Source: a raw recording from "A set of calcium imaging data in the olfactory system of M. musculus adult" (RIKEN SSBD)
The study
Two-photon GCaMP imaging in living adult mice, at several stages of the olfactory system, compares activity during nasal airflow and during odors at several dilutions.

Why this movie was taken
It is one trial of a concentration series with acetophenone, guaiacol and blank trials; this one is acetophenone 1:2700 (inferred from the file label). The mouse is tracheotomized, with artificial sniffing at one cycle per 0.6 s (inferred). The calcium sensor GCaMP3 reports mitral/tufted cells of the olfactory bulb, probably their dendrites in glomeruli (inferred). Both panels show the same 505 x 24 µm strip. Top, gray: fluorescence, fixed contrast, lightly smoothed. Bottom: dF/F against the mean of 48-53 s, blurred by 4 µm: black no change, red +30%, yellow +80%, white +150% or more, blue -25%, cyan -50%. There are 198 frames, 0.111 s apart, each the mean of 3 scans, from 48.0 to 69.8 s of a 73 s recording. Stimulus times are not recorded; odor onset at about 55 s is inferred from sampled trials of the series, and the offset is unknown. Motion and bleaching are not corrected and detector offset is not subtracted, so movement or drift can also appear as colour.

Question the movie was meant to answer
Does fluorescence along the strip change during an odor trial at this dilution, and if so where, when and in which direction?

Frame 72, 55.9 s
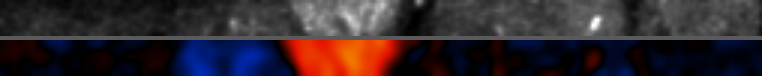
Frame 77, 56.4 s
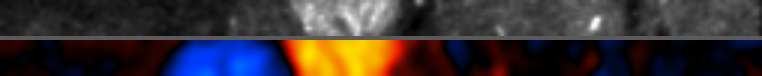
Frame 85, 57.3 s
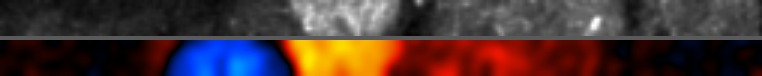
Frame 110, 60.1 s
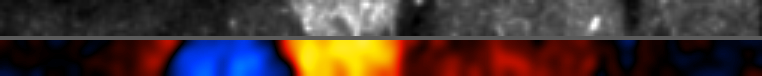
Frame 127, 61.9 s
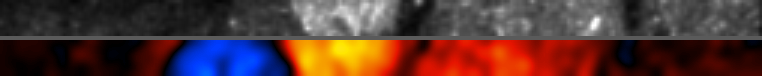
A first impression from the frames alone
Suppression behaves like a switch: flat during odor, independent of the excited patch's ripple, and released within about 0.3 s. Frames: the neighbour's mitral/tufted dendrites sink to about 25% below their mean by 56.4-56.6 s and stay there with almost no sniff rhythm. Meanwhile the adjacent excited glomerulus swings between about 40 and 80% and later weakens. At 62.3 s the neighbour is still about 21% below, although the excited patch has already fallen to about 22% above. By 62.5 s it is nearly level, and full-sized sniff swings follow with no lasting after-effect. Established knowledge: lateral inhibition through bulb interneurons, or loss of receptor-axon input, can lower mitral/tufted calcium. Inference: inhibition that scaled with the excited patch should ripple and weaken with it. The plateau therefore suggests a saturated inhibitory state, a calcium floor, or reduced sensory input while odor is present. The region lost during odor closely matches the region that swung with airflow at 51.9 s, as expected if airflow-driven tonic calcium is removed.

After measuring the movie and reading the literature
Odor silences one glomerulus's airflow rhythm near a floor
In both acetophenone trials examined from one mouse, one cluster of nerve-cell branches in the smell centre almost stopped following the airflow and sat near its apparent silent level while its neighbour was excited, then regained its rhythm, quickly in one trial and gradually in the other.

What cannot be tested comes first. This is one glomerulus in one mouse with one trial per condition; there is no receptor-axon imaging, drug, airflow trace or raw offset. Cause is therefore untested. One claim fails its replicate: fast full release occurs in 1 of 2 acetophenone trials. At 1:100 recovery spreads over three or more sniffs.

The plateau itself is seen in 2 of 2 acetophenone trials. Before odor the glomerulus N swings with every sniff, amplitude 0.079. During acetophenone 1:2700 it sits at -0.24 with a ripple of 0.011, while adjacent E ripples at 0.166 around +0.66; at 1:100 N sits at -0.22. A blank gives only a small dip with rhythm kept, and two guaiacol trials excite N instead. Motion, display and three-scan averaging, which retains 94.5% of the rhythm, do not explain it.

'Switch' is too strong even at 1:2700. Entry is an exponential fall, and exit is a partial then a full sniff pulse, whose rise slightly exceeds a normal one (0.275 against 0.229).

The simplest account is that N's airflow drive is withheld and calcium decays. Deleting sniff pulses reproduces 95-98% of the variance, but releases too fast at 1:100. Ripple falls with mean level across movies (r 0.95). Predicting the floor without any acetophenone data gives -0.26 or -0.31, depending on which guaiacol windows are used; the plateaus lie slightly above these, so N is near a floor rather than proven at it. The blank also strays from the rule, and E follows a similar line, so the relation is not special to N.

This qualifies the finding's logic. Near-silent cells cannot ripple, so not following E's ripple does not argue against inhibition. Better evidence is that at 1:100 N recovers to -0.03 while E is still +0.61. That speaks against control proportional to E. It does not exclude inhibition from elsewhere: N's recovery at 1:100 coincides with the collapse of the left glomerulus, though that glomerulus is hardly active at 1:2700. At 1:100 N and E also drift together (r -0.96), over a very small range of N.

Odor-suppressed mitral/tufted glomeruli are known. The nearest paper opened, PMC8059884, linked them to reduced glutamate input, whereas PMC8578712 argued for feedforward inhibition. What remains possibly new is narrow: near-complete rhythm loss at a similar depth across a 27-fold dilution range in one glomerulus. The likely source paper was not readable and may plot this trial. I judge it a new case of a known kind; receptor-axon or glutamate imaging in the same glomerulus would separate the causes.

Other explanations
1. Inhibition proportional to E. For: onset in the same sniff cycle in 2 of 2 trials; r -0.96 at 1:100. Against: N/E ripple gain near zero in 2 of 2; N recovers while E remains high, 1 of 1 trial where this could be seen. About 5%.

2. Saturated or silencing inhibition from other glomeruli. For: predicts the same low plateau, lost ripple and concentration independence; at 1:100 N's recovery coincides with collapse of the left glomerulus L (0.86 to 0.10 between windows starting 60.0 and 61.8 s). Against: L is only +0.02 at 1:2700 with the same N depth, so L cannot be the sole common source; unimaged glomeruli remain. L's collapse may simply mark odor offset. About 40%.

3. Lost sensory or glutamatergic input. For: guaiacol excites the same glomerulus, so suppression is odor-specific; precedent in PMC8059884. Against: no receptor-axon or glutamate imaging here; PMC8578712 argued for feedforward inhibition. About 50%.

4. Reduced airflow during delivery. The blank shows a small dip (-0.062) with ripple kept, and E keeps its ripple. About 3% as sole cause.

5. Motion, focus, bleaching, spill or display. Reversible, column-matched, drift at most 0.9 um. Under 3%.

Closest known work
Nearest: PMC8059884 (passages read). Dual glutamate/calcium imaging on M/T dendrites; suppressive calcium responses nearly always accompanied by glutamate suppression, little evidence for lateral or feedforward inhibition. Same: odor-suppressed M/T glomeruli. Left as possibly new: near-complete loss of the sniff rhythm at a similar depth across a 27-fold dilution range, in one glomerulus that another odor excites, near the level extrapolated from guaiacol trials.
PMC8578712 (passages read): suppressive M/T GCaMP6f responses persist under GABA-B block and vanish with APV+NBQX; favours feedforward inhibition. Differs: no concentration-floor or ripple relation in the passages read.
PMC13116878 (passages read): basal glomerular activity partly airflow- and OSN-driven, permits graded decreases; TTX defines a silent level. Differs: awake mice, Twitch-2B.
PMC7335155 (passages read): OSN antagonism in mixtures. Differs: not single-odor suppression of airflow drive.
Not opened: Iwata 2017, Inagaki 2020, Economo 2016; PMC7443284 not in the open collection.

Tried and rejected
Proportional inhibition by E: not favoured (gain, release at 1:100). Switch-like release as a general property: 1 of 2 trials. Strict 'at the floor': weakened to 'near' by the held-out test. Residual ripple keeping N's own phase: in 5 of 6 short plateau windows it is within 24 degrees of N's baseline and 55-119 degrees from E's phase; the sixth (amplitude 0.001) is uninformative. Own rhythm is favoured over in-phase spill from E, but amplitudes are small and an inhibitory effect of E with delay is not excluded. E shows a similar ripple-mean line (27 windows, r 0.84, intercept -0.256), so the relation may be generic and not special to N. Motion, duplicates, clipping: rejected. Gray-panel absolute fluorescence: abandoned, unknown black level. Tests that cannot be run here: replicate trials, other mice, offset-subtracted raw data, receptor-axon imaging, GABA block, stimulus or airflow traces. A check opened an unrelated paper from a guessed id.

